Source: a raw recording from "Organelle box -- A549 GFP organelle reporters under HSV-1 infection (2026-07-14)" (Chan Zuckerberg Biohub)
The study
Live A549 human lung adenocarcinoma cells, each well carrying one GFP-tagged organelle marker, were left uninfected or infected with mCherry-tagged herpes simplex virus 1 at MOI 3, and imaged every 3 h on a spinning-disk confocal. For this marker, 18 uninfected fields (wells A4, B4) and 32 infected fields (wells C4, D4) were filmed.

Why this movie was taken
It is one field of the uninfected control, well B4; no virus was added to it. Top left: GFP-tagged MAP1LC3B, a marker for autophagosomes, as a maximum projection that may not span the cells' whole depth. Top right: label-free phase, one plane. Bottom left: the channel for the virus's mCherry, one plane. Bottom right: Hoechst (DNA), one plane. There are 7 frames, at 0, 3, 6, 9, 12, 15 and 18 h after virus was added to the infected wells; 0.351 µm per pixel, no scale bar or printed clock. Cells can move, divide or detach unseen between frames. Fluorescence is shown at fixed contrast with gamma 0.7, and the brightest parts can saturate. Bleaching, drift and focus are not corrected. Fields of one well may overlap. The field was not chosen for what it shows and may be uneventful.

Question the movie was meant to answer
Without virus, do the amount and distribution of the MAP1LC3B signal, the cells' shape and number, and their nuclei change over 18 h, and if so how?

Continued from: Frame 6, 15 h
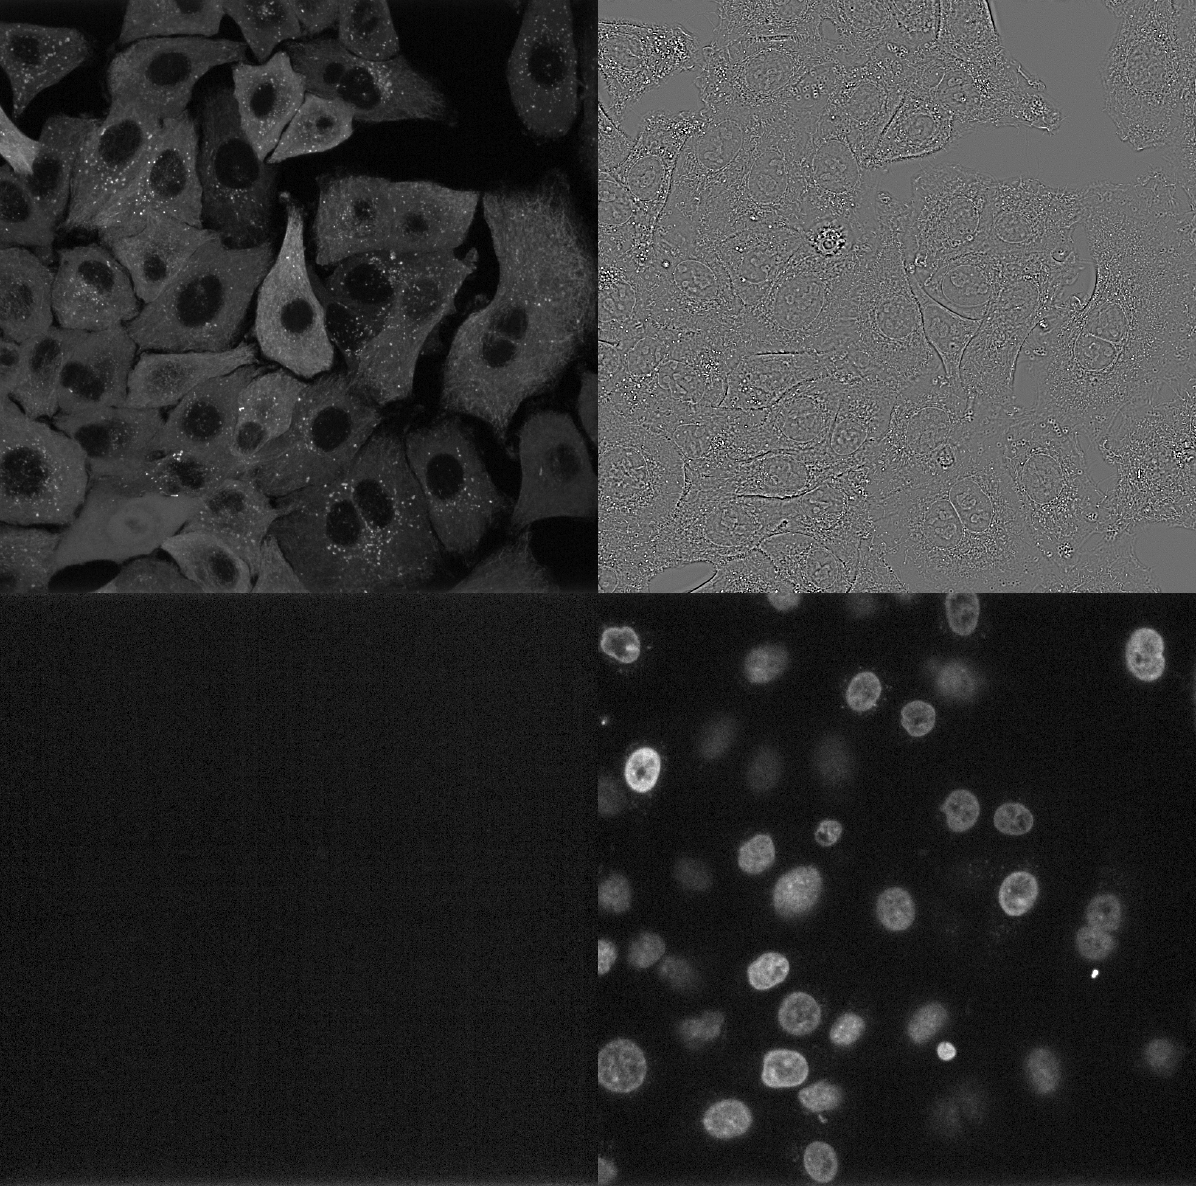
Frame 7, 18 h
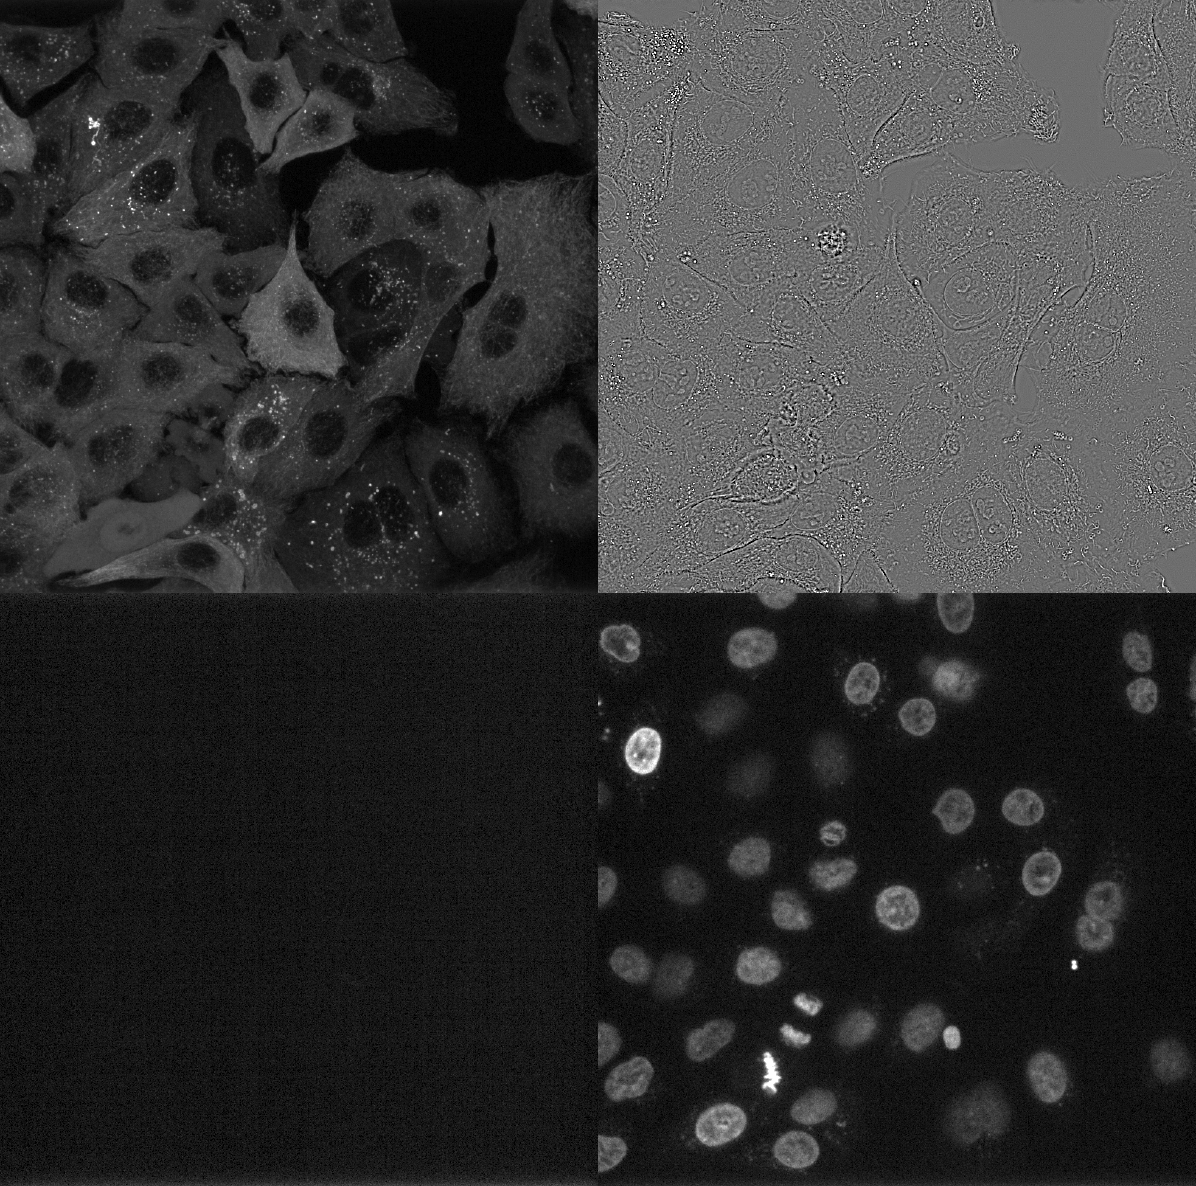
The cells are still cycling at 18 h, now caught at successive stages of mitosis. In the lower island, one cell has its chromosomes aligned in a metaphase plate, and its neighbour has two compact, parallel chromatin masses, as in anaphase or telophase. The cell at the upper right and a large left-central cell have each been replaced by two cells with smaller, decondensed nuclei, so mitosis through nuclear reassembly probably took less than 3 h.

The two mitotic cells show dim MAP1LC3B with few puncta, and a bright cluster in their area at 15 h is gone. This again fits mitotic suppression of autophagosome formation, although rounding could place puncta outside the projection. Fuzzy patches of haze remain between the separating chromatin masses, perhaps tag on midzone microtubules. Two interphase cells beside the mitotic pair hold more large puncta, from renewed formation or slower clearance, while the lower binucleate cell has slightly fewer than at 15 h. In an upper-left cell a saturated cluster with a thin tail, about 10 µm long in all, has appeared beside the nucleus: probably gathered, tubulating autolysosomes, or aggregated tag.

The suspected dying nucleus looks more fragmented, partly restoring that reading. mCherry remains absent. Over 18 h, growth and division have crowded the field. MAP1LC3B has varied cell by cell on top of a shared decline: mean signal per cell area is down about a third, although the field's total is not, as expected if spreading cells thin and dilute it.

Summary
These uninfected A549 cells spread, migrated and divided while autophagy varied cell by cell over a slow shared decline in MAP1LC3B per cell area. MAP1LC3B reports a soluble pool as haze and mostly autophagosomes as puncta, whose number balances formation against lysosomal clearance. From 0 to 6 h, rounded cells flattened, gaps began to close and bright puncta dimmed, most steeply by 3 h; haze in the large binucleate cell was fibrous from the start, perhaps tag along microtubules. At 9 h, two cells were in anaphase or early cytokinesis with few puncta. The central one had been puncta-rich and had chromatin left between its separating masses. By 12 h, nuclei had re-formed and puncta again surrounded the central daughters, as expected if mitosis suppresses autophagosome formation and exit releases it (PMC7138195), although rounding and overlap could mimic this and LC3 puncta are a poor clock for so brief an event. Further divisions filled gaps by 15 h. At 18 h, a metaphase cell and an anaphase or telophase neighbour showed that proliferation continued. A pyknotic body, present from 0 h, and one suspected dying nucleus persisted, so any death was limited and uncertain.

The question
Yes, modestly. Detected nuclei rise from about 41 to 51, including cells entering from outside, and cell cover from 44% to 71% of the field. Cells change from separated, often rounded or spindle-shaped forms to a flatter, nearly continuous sheet. Nuclei stay mostly oval but flatten, median area rising from about 136 to 169 µm², while Hoechst intensity roughly halves; 9 and 18 h show the clearest mitoses. Mean MAP1LC3B per cell area falls by about a third and bright puncta per cell area by more than half, yet the field's total signal does not fall. Three other uninfected fields show the same direction with smaller or similar size. Thinning and dilution by spreading explain this most simply; bleaching, focus and, in this field, real loss of bright puncta by 3 h may add. On top of it, individual cells change strongly, including puncta loss around mitosis (6, 9 and 12 h) and large puncta in some interphase cells at 18 h. None of this gives flux. mCherry stays at background throughout.

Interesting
1. The central lineage stays Hoechst-dim: faint at 0, 3 and 6 h, about a quarter as bright as the other anaphase at 9 h although in focus, and nearly unstained afterward although its nuclei are evident in phase. A Hoechst-exporting, ABCG2-high side population of about 6% has been sorted from A549 cells (PMC6000669), so inherited efflux may explain this better than focus alone. Confidence is moderate; image Hoechst stacks with an ABCG2 inhibitor.

2. One lower-left cell keeps a bright, almost puncta-free pool from 0 to 18 h, as strong over the nucleus as in the cytoplasm (ratio 1.0 to 1.1, against a median of 0.4 to 0.7 in its neighbours). Free GFP distributes equally in this way in other cells (PMC2843706), so it may hold cleaved or free tag, or MAP1LC3B with little lipidation. The pattern is fairly certain, the cause is not; co-stain endogenous LC3, and test puncta formation with Torin 1 and bafilomycin.

3. Two apparent daughters low in the field, separate at 9 h, seem to share one puncta-rich cell from 12 to 18 h, suggesting cytokinesis failure. Confidence is moderate to low; use minute-scale membrane and midbody imaging, and compare puncta in mono- and binucleate cells.

